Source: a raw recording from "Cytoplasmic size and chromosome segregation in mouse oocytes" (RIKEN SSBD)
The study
Oocytes are unusually large cells, and their chromosome segregation in meiosis is error prone. The authors make the cytoplasm of mouse oocytes smaller (halved) or larger (doubled), film controls alongside, and examine the acentrosomal spindle, the chromosomes and the timing of anaphase.

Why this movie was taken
It is one of many raw recordings made so that oocytes of different cytoplasmic size could be compared. The file name points to Figure 1C, but whether this oocyte is halved, doubled or a control was not recorded, nor was the stage at the first frame. Left panel: confocal fluorescence, maximum projection of 11 planes 4 µm apart; green (EGFP) is probably spindle microtubules and magenta (mCherry) probably chromosomes, both inferred. Right panel: transmitted light, middle plane only. Each field is 53 µm wide, 0.119 µm per pixel. 200 frames, about 4.87 min apart, 0 to 968.8 min; 22 frames are missing and black. Whole-field jumps are probably microscope re-centring. Images are smoothed, with fixed contrast per channel and bleaching uncorrected. Nobody selected this recording for its content, so it may be uneventful.

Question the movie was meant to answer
How do the spindle and chromosomes of this oocyte change over meiosis I, if they do, and when?

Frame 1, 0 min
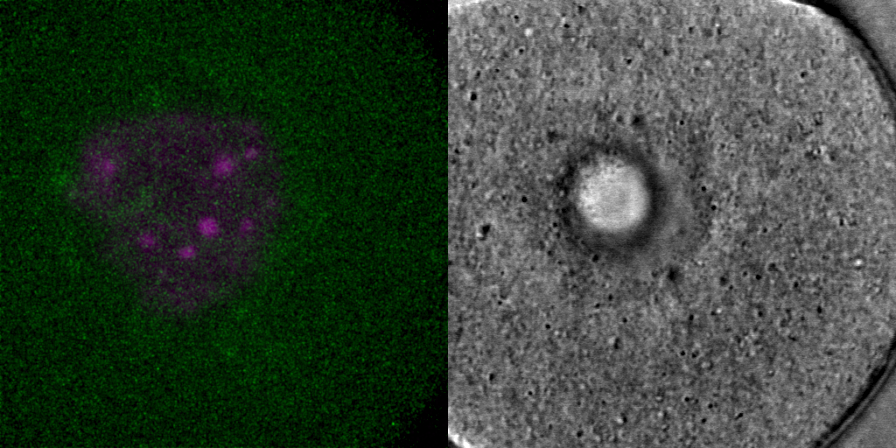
This is a mouse oocyte, a large cell that enters meiosis I after a long prophase arrest in which its nucleus, the germinal vesicle, holds 20 pairs of homologous chromosomes. In other mouse oocytes, Cdk1 activation breaks down the nuclear envelope. Microtubules then grow around the chromosomes from many acentriolar organizing centres and sort into a bipolar spindle, which aligns the bivalents. The spindle moves to the cortex, and at anaphase half of the chromosomes go into a small polar body. The experiment asks how cytoplasmic volume, which sets the supply of spindle components and dilutes nuclear factors, affects this process.

Here the oocyte is still at the germinal vesicle stage. The probable chromosome marker stays confined to a nuclear area about 24 µm across, with a large nucleolus of about 10 µm, so the envelope still holds; its angular outline is probably a deformation of a soft nucleus. The marker concentrates in several scattered foci, probably clustered heterochromatin, over a diffuse pool that is likely unbound. The probable microtubule marker is mostly diffuse in the cytoplasm, with faint patches around the nucleus that could be organizing centres; no spindle exists. Arcs of the cell edge fit a cell about 70 µm across with the nucleus near its centre. That is nearer a whole oocyte than a halved or doubled one, although its size class was not recorded.

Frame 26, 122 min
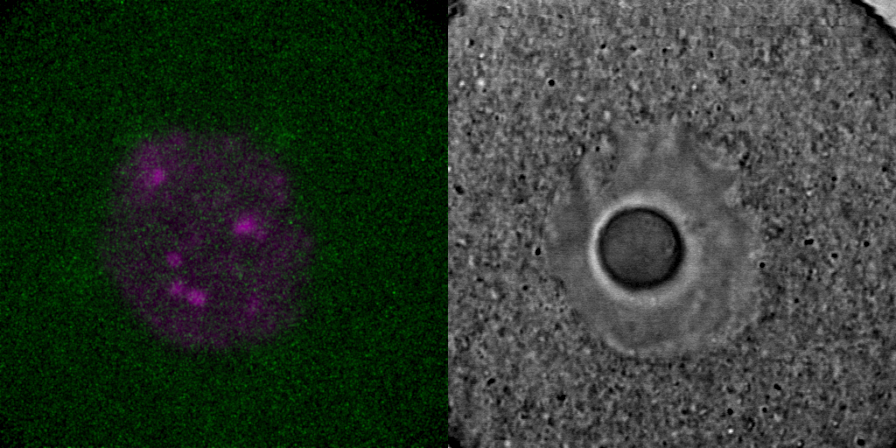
The oocyte is still in prophase arrest, or at least has not committed to meiosis I. The nuclear envelope holds through 122 min, keeping the chromosome marker inside a nucleus about 25 µm wide and cytoplasmic granules out of the smooth nucleoplasm.

The envelope is soft and keeps changing shape, with lobes and indentations appearing at different places. In other mouse oocytes, mainly actin-driven stirring of the cytoplasm, with some contribution from microtubules, agitates the nucleus this way (PMC9424315), so similar forces probably act here. The nucleolus remains round and about 10 µm across; its changed contrast mainly reflects focus. Chromatin foci persist with small rearrangements, without resolving into separate bivalents. Microtubules form only faint perinuclear patches, with no spindle.

In other mouse oocytes, breakdown often follows release from arrest within about two hours, so Cdk1 activity is probably still below threshold. Whether an inhibitor is present is unknown.

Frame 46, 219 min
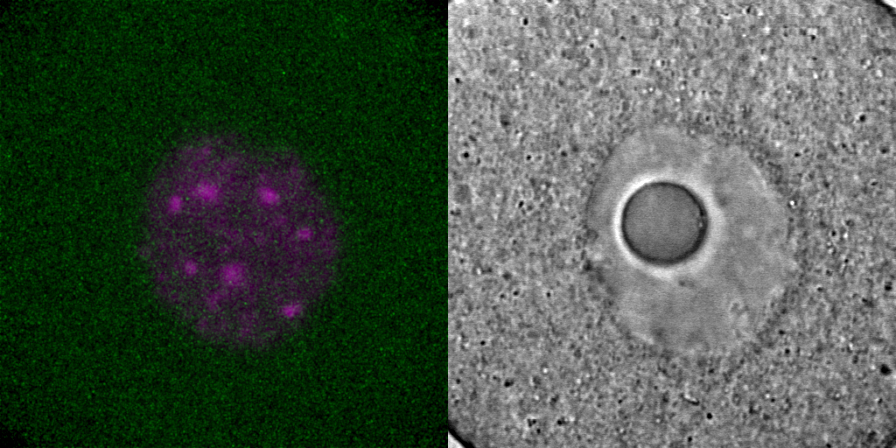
The oocyte still has not entered meiosis I: at 219 min the nuclear envelope still confines the chromosome marker to a nucleus about 23–25 µm across, and the nucleolus remains round. Breakdown would disperse this marker, and in other mouse oocytes the nucleolus disassembles around that time. Arrest this long makes a sustained block on Cdk1 more likely, from high cAMP, an inhibitor or incompetence; the movie cannot tell which.

The seven or so chromatin foci, probably clustered pericentromeric heterochromatin, rearrange without condensing into bivalents. They lie scattered through the nucleus, with no closed chromatin ring around the nucleolus, although such a ring is clear in three other oocytes of this dataset filmed around envelope breakdown. This resembles the non-surrounded configuration, whose oocytes break down the nucleus and extrude polar bodies less often than surrounded ones (PMC8082495), so incomplete maturity is a possible reason for the wait; the marker is dim, and a faint ring could be missed.

The envelope keeps deforming reversibly, scalloped at 136 min and smoother with a shallow notch now. The perinuclear microtubule patches are no longer distinct, giving no sign of spindle assembly. The cell still fits a diameter of about 70 µm, with the nucleus near its centre.

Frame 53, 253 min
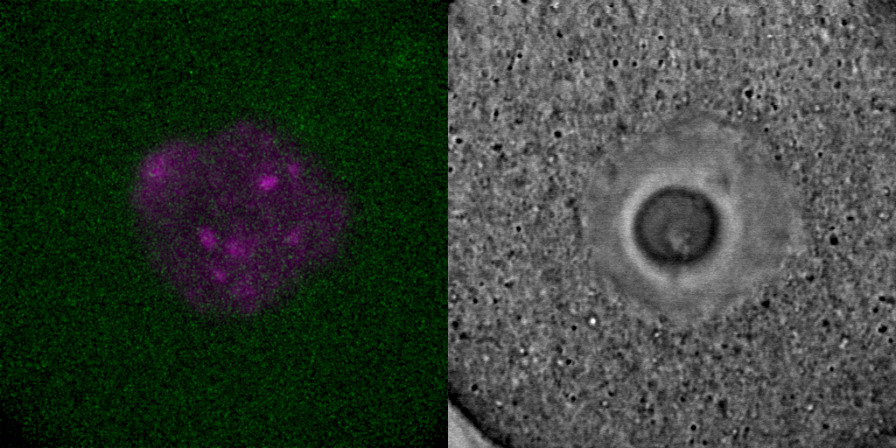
The oocyte remains in prophase arrest. At 253 min the envelope still retains the chromosome marker and excludes cytoplasmic granules, while the nucleolus stays round, so Cdk1 has probably not reached the level needed for breakdown.

Cytoplasmic forces continue to remodel the soft envelope. Most indentations come and go between frames, but one lobe bulges out from about 229 min and is still there at 253 min, with a chromatin focus inside it. That focus may be tethered to the envelope, as heterochromatin often is, though the movie does not test this. Another focus keeps its place beside the nucleolus and matches a small dark body in transmitted light, suggesting perinucleolar chromatin. No bivalents resolve. Small pale inclusions in the nucleolus are probably vacuoles, whose visibility depends on focus.

A faint microtubule patch recurs in the cytoplasm about 15 µm from the nucleus, possibly a cytoplasmic organizing centre. It shows no growth toward a spindle.

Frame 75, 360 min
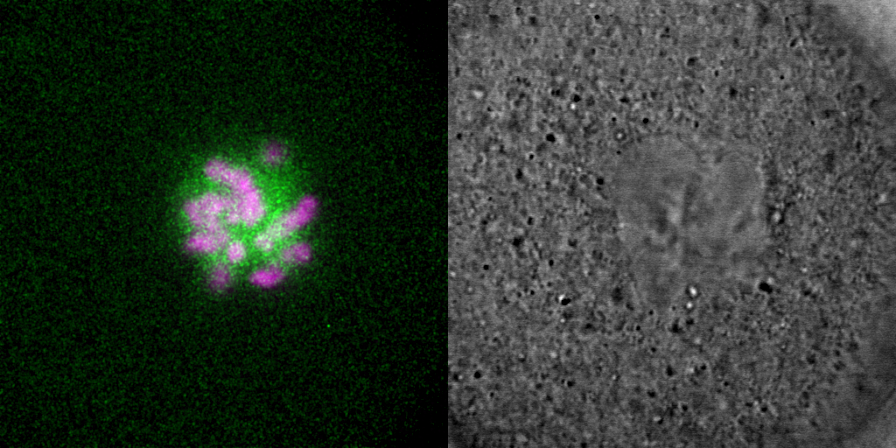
The oocyte has resumed meiosis. Before breakdown its nucleus leaves the cell centre: its distance from the nearest projected cell edge falls from about 34 to 20 µm between 253 and 297 min, and its envelope becomes smoother. Cytoplasmic forces may have moved it, although rolling of the cell around an off-centre nucleus could look similar.

The envelope then breaks down between 312 and 321 min. At 312 min nucleus and nucleolus are still intact; by 321 min the diffuse nuclear marker has dispersed and condensed, tangled chromosomes are spread through the former nucleus, while a smaller nucleolus persists; by 326 min the nucleolus is gone too. Cdk1 has probably crossed its threshold, driving chromosome condensation and then nucleolar disassembly. This rules out full incompetence; the arrest was reversible, although its cause remains unknown.

By 341 min the chromosomes separate into thicker bodies, probably bivalents, with faint microtubules among them. By 360 min microtubules form a dense ball, and the chromosomes have drawn in from about 23 to 16 µm across, many near its periphery. In other mouse oocytes, Ran-GTP around chromosomes and organizing centres promote this assembly, and motors then sort the ball into two poles; no bipolar axis is visible yet. The strong signal supports the inferred microtubule marker. A granule-poor zone persists around the spindle, so large organelles remain excluded without an envelope.

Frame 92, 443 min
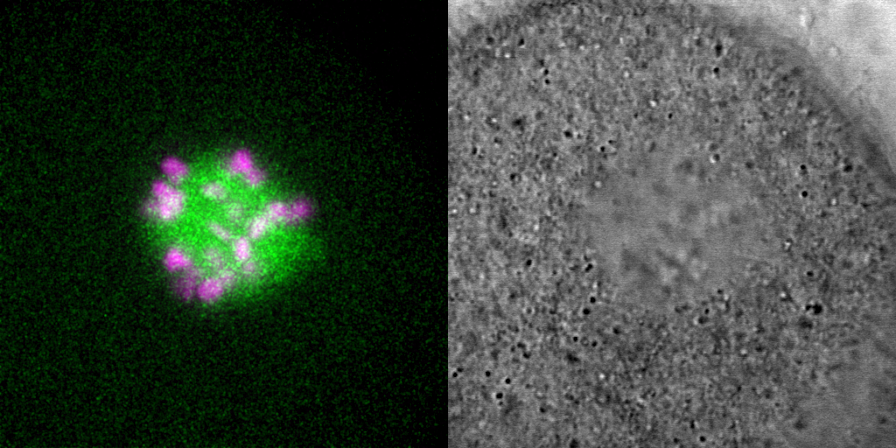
The oocyte is in prometaphase, enlarging its spindle and moving its chromosomes to the outside. By 389 min the chromosomes are separate bodies, some pointing radially. By 404–414 min most surround a dense, chromosome-poor microtubule core and have spread back to about 19–20 µm across, and the microtubule mass keeps growing to 443 min.

In other mouse oocytes, chromosome arms are pushed outward, probably by kinesins on chromatin, and form a belt around the spindle. The ring at 414 min may be such a belt seen nearly end-on, although the projection cannot prove it. At 443 min a microtubule bulge without chromosomes projects from one side, perhaps a first pole or a tilting spindle. Kinesin-5 sliding could drive the elongation, but no second pole is clear.

Chromosomes are not yet aligned about two hours after breakdown, as expected for slow acentrosomal assembly. The spindle has formed off-centre: its middle lies about 22–24 µm from the nearest projected cell edge, close to where the nucleus ended, and its own edge about 12 µm from the surface.

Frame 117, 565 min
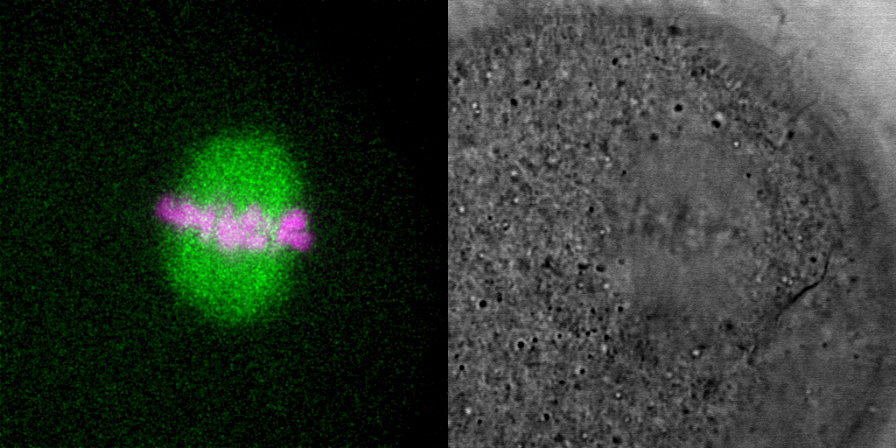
The oocyte sorts its microtubule mass into a bipolar spindle and brings its bivalents to the equator, reaching a metaphase-like arrangement. At 462 min chromosome-poor regions flank a diagonal chromosome band, and by 482 min both halves are clear, supporting the earlier bulge as an emerging pole. Kinesin-5 probably slides antiparallel microtubules apart, but length then stays near 22–23 µm, suggesting that sliding and shortening balance.

Alignment takes longer and is not steady. The chromosomes narrow to about 8 µm along the axis at 511–516 min, spread again to about 12 µm at 526–531 min, then tighten to about 6 µm by 560–565 min, roughly four hours after breakdown. Chromokinesins and kinetochore attachments probably drive this congression; the spindle axis also rocks by about 35° and back, so part of the change may be viewing angle. Outer chromosomes project beyond the microtubules, fitting the proposed belt.

The poles stay broad, as is common without centrioles. Homologues have not separated, and no pole has reached the cortex. By 565 min a sharp contour with granule-poor material beyond it, perhaps a surface fold, has appeared beside the spindle. Alignment does not show that attachments are correct or the spindle checkpoint satisfied.

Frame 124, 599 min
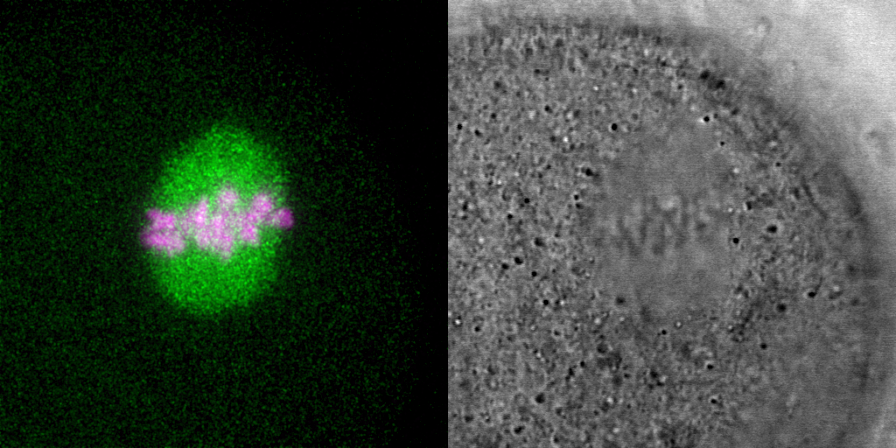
The oocyte holds a metaphase-like state while its bivalents keep moving: homologues have not separated and no anaphase begins. Two bodies or small groups leave the equator by a few micrometres at 574 min, on opposite sides, and seem to have rejoined the band by 584 min. The band then tilts through 594 min, and at 599 min it lies nearly perpendicular to the spindle axis again but is about 8–9 µm deep. The tightening at 565 min was therefore transient, or partly a matter of viewing angle, rather than completed alignment.

Kinetochore fibres probably pull individual bivalents back and forth while attachments are corrected, and the spindle may also roll, which would change the projection. Bivalents in transmitted light appear as streaks along the axis, consistent with homologues being pulled toward opposite poles, though tension is not measured.

The spindle remains about 23 µm long, so sliding and shortening still balance. It shows no clear approach to the cortex. Continued anaphase inhibition by the checkpoint is plausible but untested.

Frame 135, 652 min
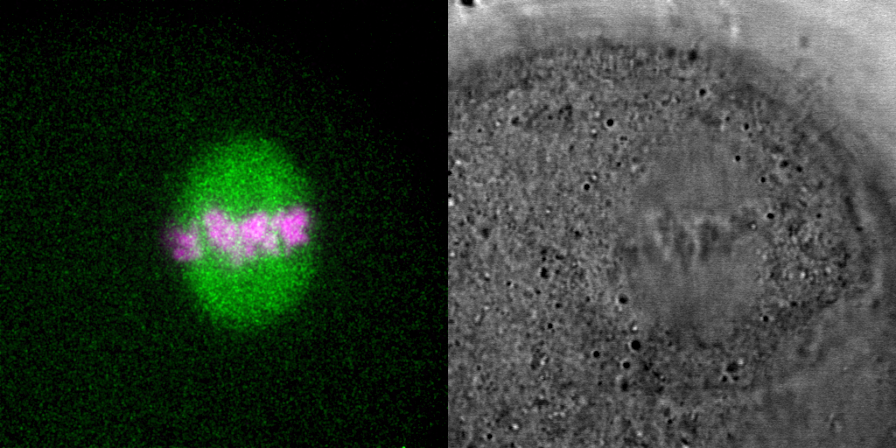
The oocyte stays in a metaphase-like state about 5.5 hours after envelope breakdown, with its bivalents spreading and then regrouping at the equator. Bodies stand several micrometres off the band from 609 min. The scatter peaks at 633–638 min, when chromosomes span about 11 µm along the spindle axis and lie on both sides of the equator; by 652 min they form a band about 6–7 µm deep. They move toward either pole and the band reforms, so this is not anaphase. Probably Aurora kinases keep releasing faulty kinetochore attachments so that bivalents can reattach, although spindle rolling could contribute to the apparent spread. The recurrence supports the view that tight alignment is not yet stable. Anaphase I often comes later than this in other mouse oocytes, so the wait alone does not show a defect.

The spindle keeps its length near 23–24 µm. The sharp contour beside it, probably the oocyte surface or a fold in it, lies within roughly 5–6 µm of one pole in the middle plane. The spindle centre is now about 18–19 µm from the projected cell edge, slightly closer than the 20–21 µm around 565 min. Granule-poor material beyond the contour makes this boundary uncertain, and migration remains unproven.

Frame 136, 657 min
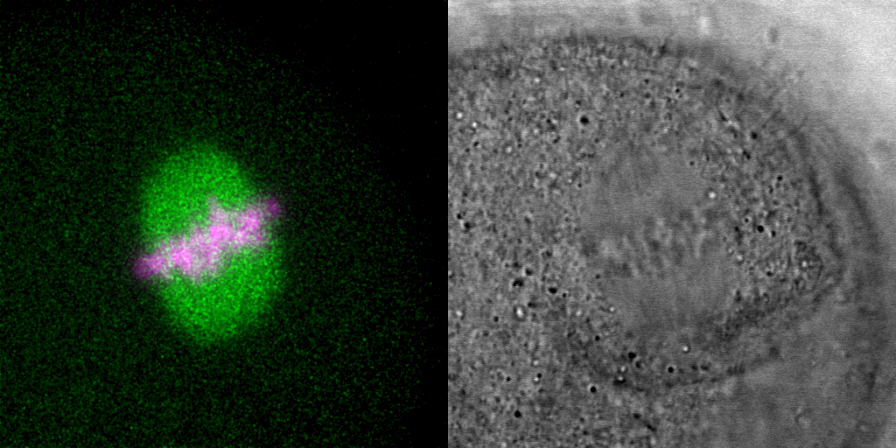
The oocyte stays in its metaphase-like state: by 657 min its bivalents still form one equatorial band about 6–7 µm deep, with no anaphase gap. The band has tilted by roughly 20° within one frame interval, and the spindle axis has turned the same way by about 10–13°. Rocking of the whole spindle therefore probably accounts for about half of the tilt. Rolling of the chromosome belt, which changes the projection, or bivalents moving individually could supply the rest, and the two cannot be separated here. The four clumps seen at 652 min now merge into a more continuous band.

One body extends a few micrometres toward a pole, so alignment remains loose, and the outermost bivalents still project beyond the microtubules. Spindle length stays near 23–24 µm, with none of the elongation expected in anaphase B. The nearby contour still lies about 5 µm from one pole. Because most of the apparent displacement is shared by the cell outline, it does not show migration toward the cortex.

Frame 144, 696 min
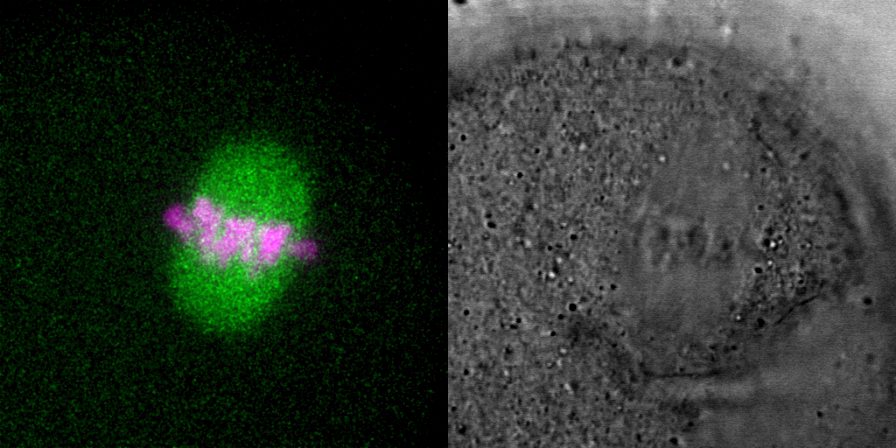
The oocyte remains in its metaphase-like state about 6.3 hours after envelope breakdown, turning its spindle while its bivalents still shift around the equator, with no anaphase gap. The band is narrow at 662 min, roughly 5 µm deep over most of its width, but reopens to about 8 µm by 672–686 min, with two tiers at one side. It stays loose to 691 min and is partly regrouped at 696 min.

The spindle axis turns steadily in one direction, by about 30° between 662 and 696 min, and the band swings by almost 40° with it. Spindle rotation therefore explains most of the swing; bivalent movements or rolling of the belt may supply the small remainder. Some bodies are drawn out along the axis, at 672 and 696 min for example, fitting bivalents pulled toward both poles without their homologues separating.

Bivalents at both margins still project beyond the microtubules. The spindle stays about 24 µm long and its pole remains about 5 µm from the nearby contour, giving no clear sign of anaphase B or migration.

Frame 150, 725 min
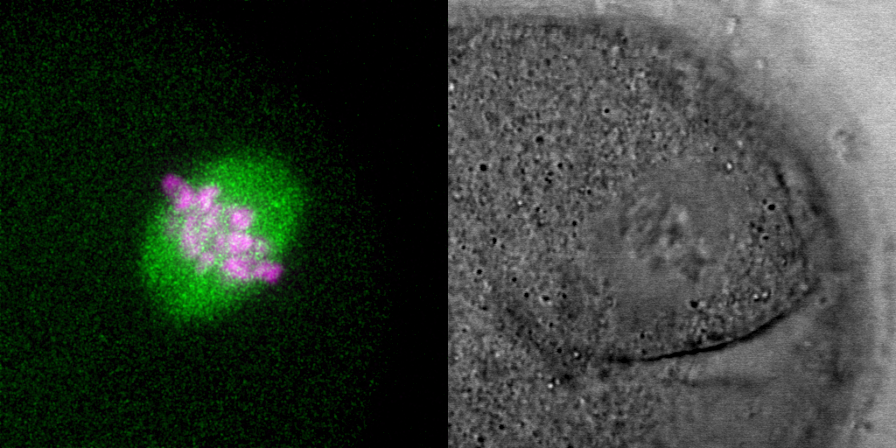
The oocyte is still in its metaphase-like state about 6.8 hours after envelope breakdown, and its bivalents again open out from a compact band without anaphase starting. The band is about 5 µm deep at 706 min, loosens and partly regroups through 716 min, then widens to about 9 µm by 725 min. Chromosomes now sit around a paler centre, with bodies at both ends still joining the two sides, so they are not two separated sets.

This arrangement probably shows the chromosome belt tilted toward the viewer, supporting the earlier belt idea, as the spindle's projected length is also about 1 µm shorter, near 23 µm. Renewed loss of alignment, or bivalents stretching just before anaphase, could contribute; the movie does not yet separate these. The spindle axis keeps turning in the same direction, by about 25° since 696 min, partly with the surrounding cell. The nearer pole stays about 4–5 µm from the contour, so neither migration nor anaphase B elongation is evident.

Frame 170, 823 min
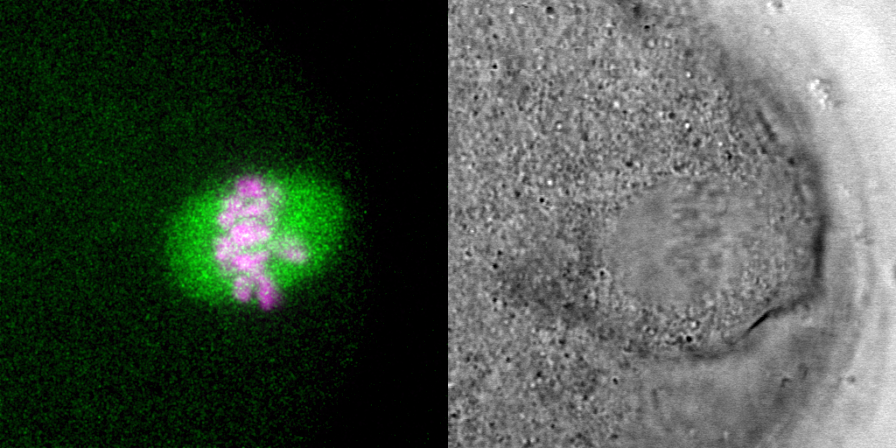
The oocyte swings its spindle to face the outer cell edge without entering anaphase, about 8.5 hours after envelope breakdown. From 740 to 823 min the spindle axis turns by about 50°, mostly in one direction with short reversals between 774 and 798 min. The surrounding cell outline turns much less, so this is more than whole-cell rotation. One pole now points at the nearby surface, about 3–4 µm away in projection. The spindle's centre has also come closer, from about 19 to 14 µm from the projected cell edge, which turning alone cannot produce. Actin-driven migration, as in other mouse oocytes, is the likelier cause, although rolling of the cell could bring an off-centre spindle toward the edge in projection.

The bivalents regroup into a band about 5 µm deep at 759 min, so the opening at 725 min was not early anaphase. They scatter again to about 12 µm at 798 min. By 823 min most have returned to the equator, but one body lies about 6 µm toward the outward-facing pole. It may be a bivalent with unstable attachments, which could sustain checkpoint inhibition; in other mouse oocytes a single bivalent can keep the checkpoint active (PMC3220673). Projected spindle length falls from about 25 to 22 µm, the opposite of anaphase elongation.

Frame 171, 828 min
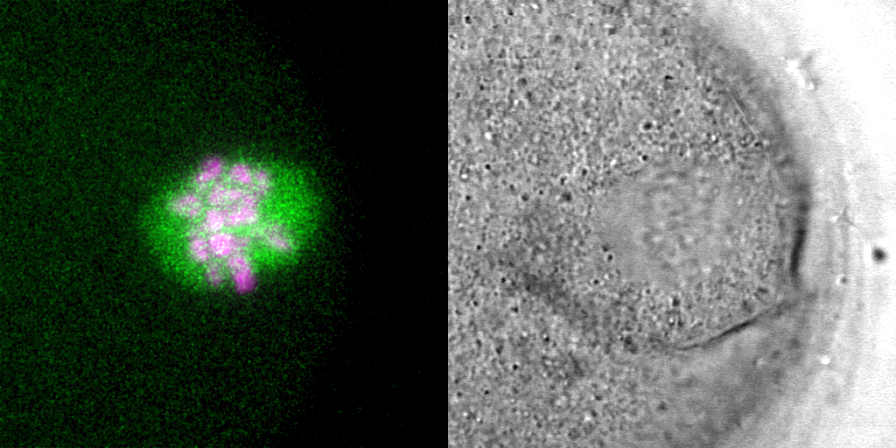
The oocyte's bivalents spread out of their equatorial band within one frame interval, about 8.5 hours after envelope breakdown. At 823 min most lay in one band, but by 828 min they span about 11–12 µm along the spindle axis. The body displaced toward the outward-facing pole is still there, and another now lies toward the inner pole. The other chromosomes are spread across the equator rather than divided into two sets, so this is not clear anaphase. Early loss of cohesion cannot be excluded, because more separate bodies are now visible and paired homologues cannot be identified.

The spindle's projected length has also shortened, from about 24 µm at 813 min to 21–22 µm now, so the spindle has probably tipped out of the imaging plane, which would spread a tilted chromosome belt in projection. Attachment turnover may let individual bivalents move as well, as in the earlier reversible scatters. The outward pole is still about 3 µm from the surface; spindle and cell edge shifted together, so no further approach is shown.

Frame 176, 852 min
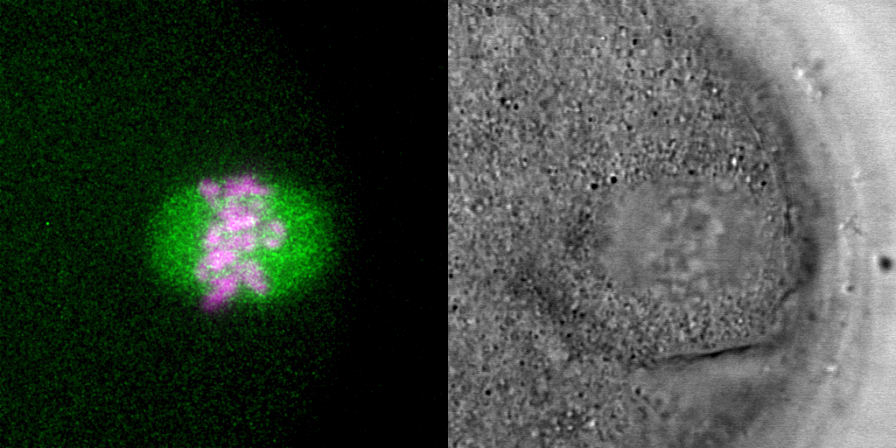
The oocyte pulls its bivalents back toward the equator, so the scatter at 828 min was not anaphase. This also weakens the possibility of early cohesion loss, although homologue pairs still cannot be identified. The chromosomes regroup into a band roughly 7 µm deep by 837 min, reopen to about 12 µm at 842–847 min, and by 852 min mostly occupy one band again, with a single body about 4–5 µm toward the outward-facing pole. Whether it is the same body displaced earlier cannot be followed through the crowding.

Opposing kinetochore pulls and attachment turnover probably drive this cycling. The spindle also turns by about 20–25° between 837 and 842 min, as the band reopens, so a tilted belt may exaggerate the spread.

Nearly nine hours after envelope breakdown, the spindle is still about 22 µm long, without anaphase elongation. Its outward pole lies about 2–3 µm from the surface, too small a change to show further migration. The fold in the surface reshapes, but no polar body protrudes.

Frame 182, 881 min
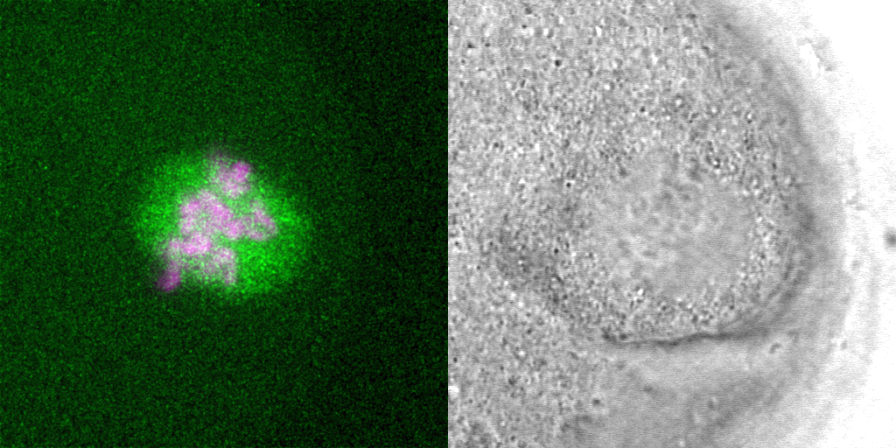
The oocyte turns its spindle inside a nearly still cell and loosens its chromosome band again, about 9.4 hours after envelope breakdown, without starting anaphase. Between 857 and 867 min the spindle axis swings by roughly 25–30°, then holds. Actin or cytoplasmic flow may be moving it. Its outward pole now faces the corner between the surface and the fold, about 4–5 µm from the contour, so the earlier 2–3 µm gap was not stable cortical anchoring.

As the spindle turns, bivalents spread to about 12 µm along the axis by 871 min. By 881 min most regroup within about 8 µm, though one body still lies toward the outward pole. At 876 min that side shows a small loop, possibly a ring bivalent with homologues still joined by chiasmata, although overlapping chromosomes could look the same.

Spindle length stays near 22 µm. The higher background at 881 min affects both panels, so it does not indicate microtubule disassembly.

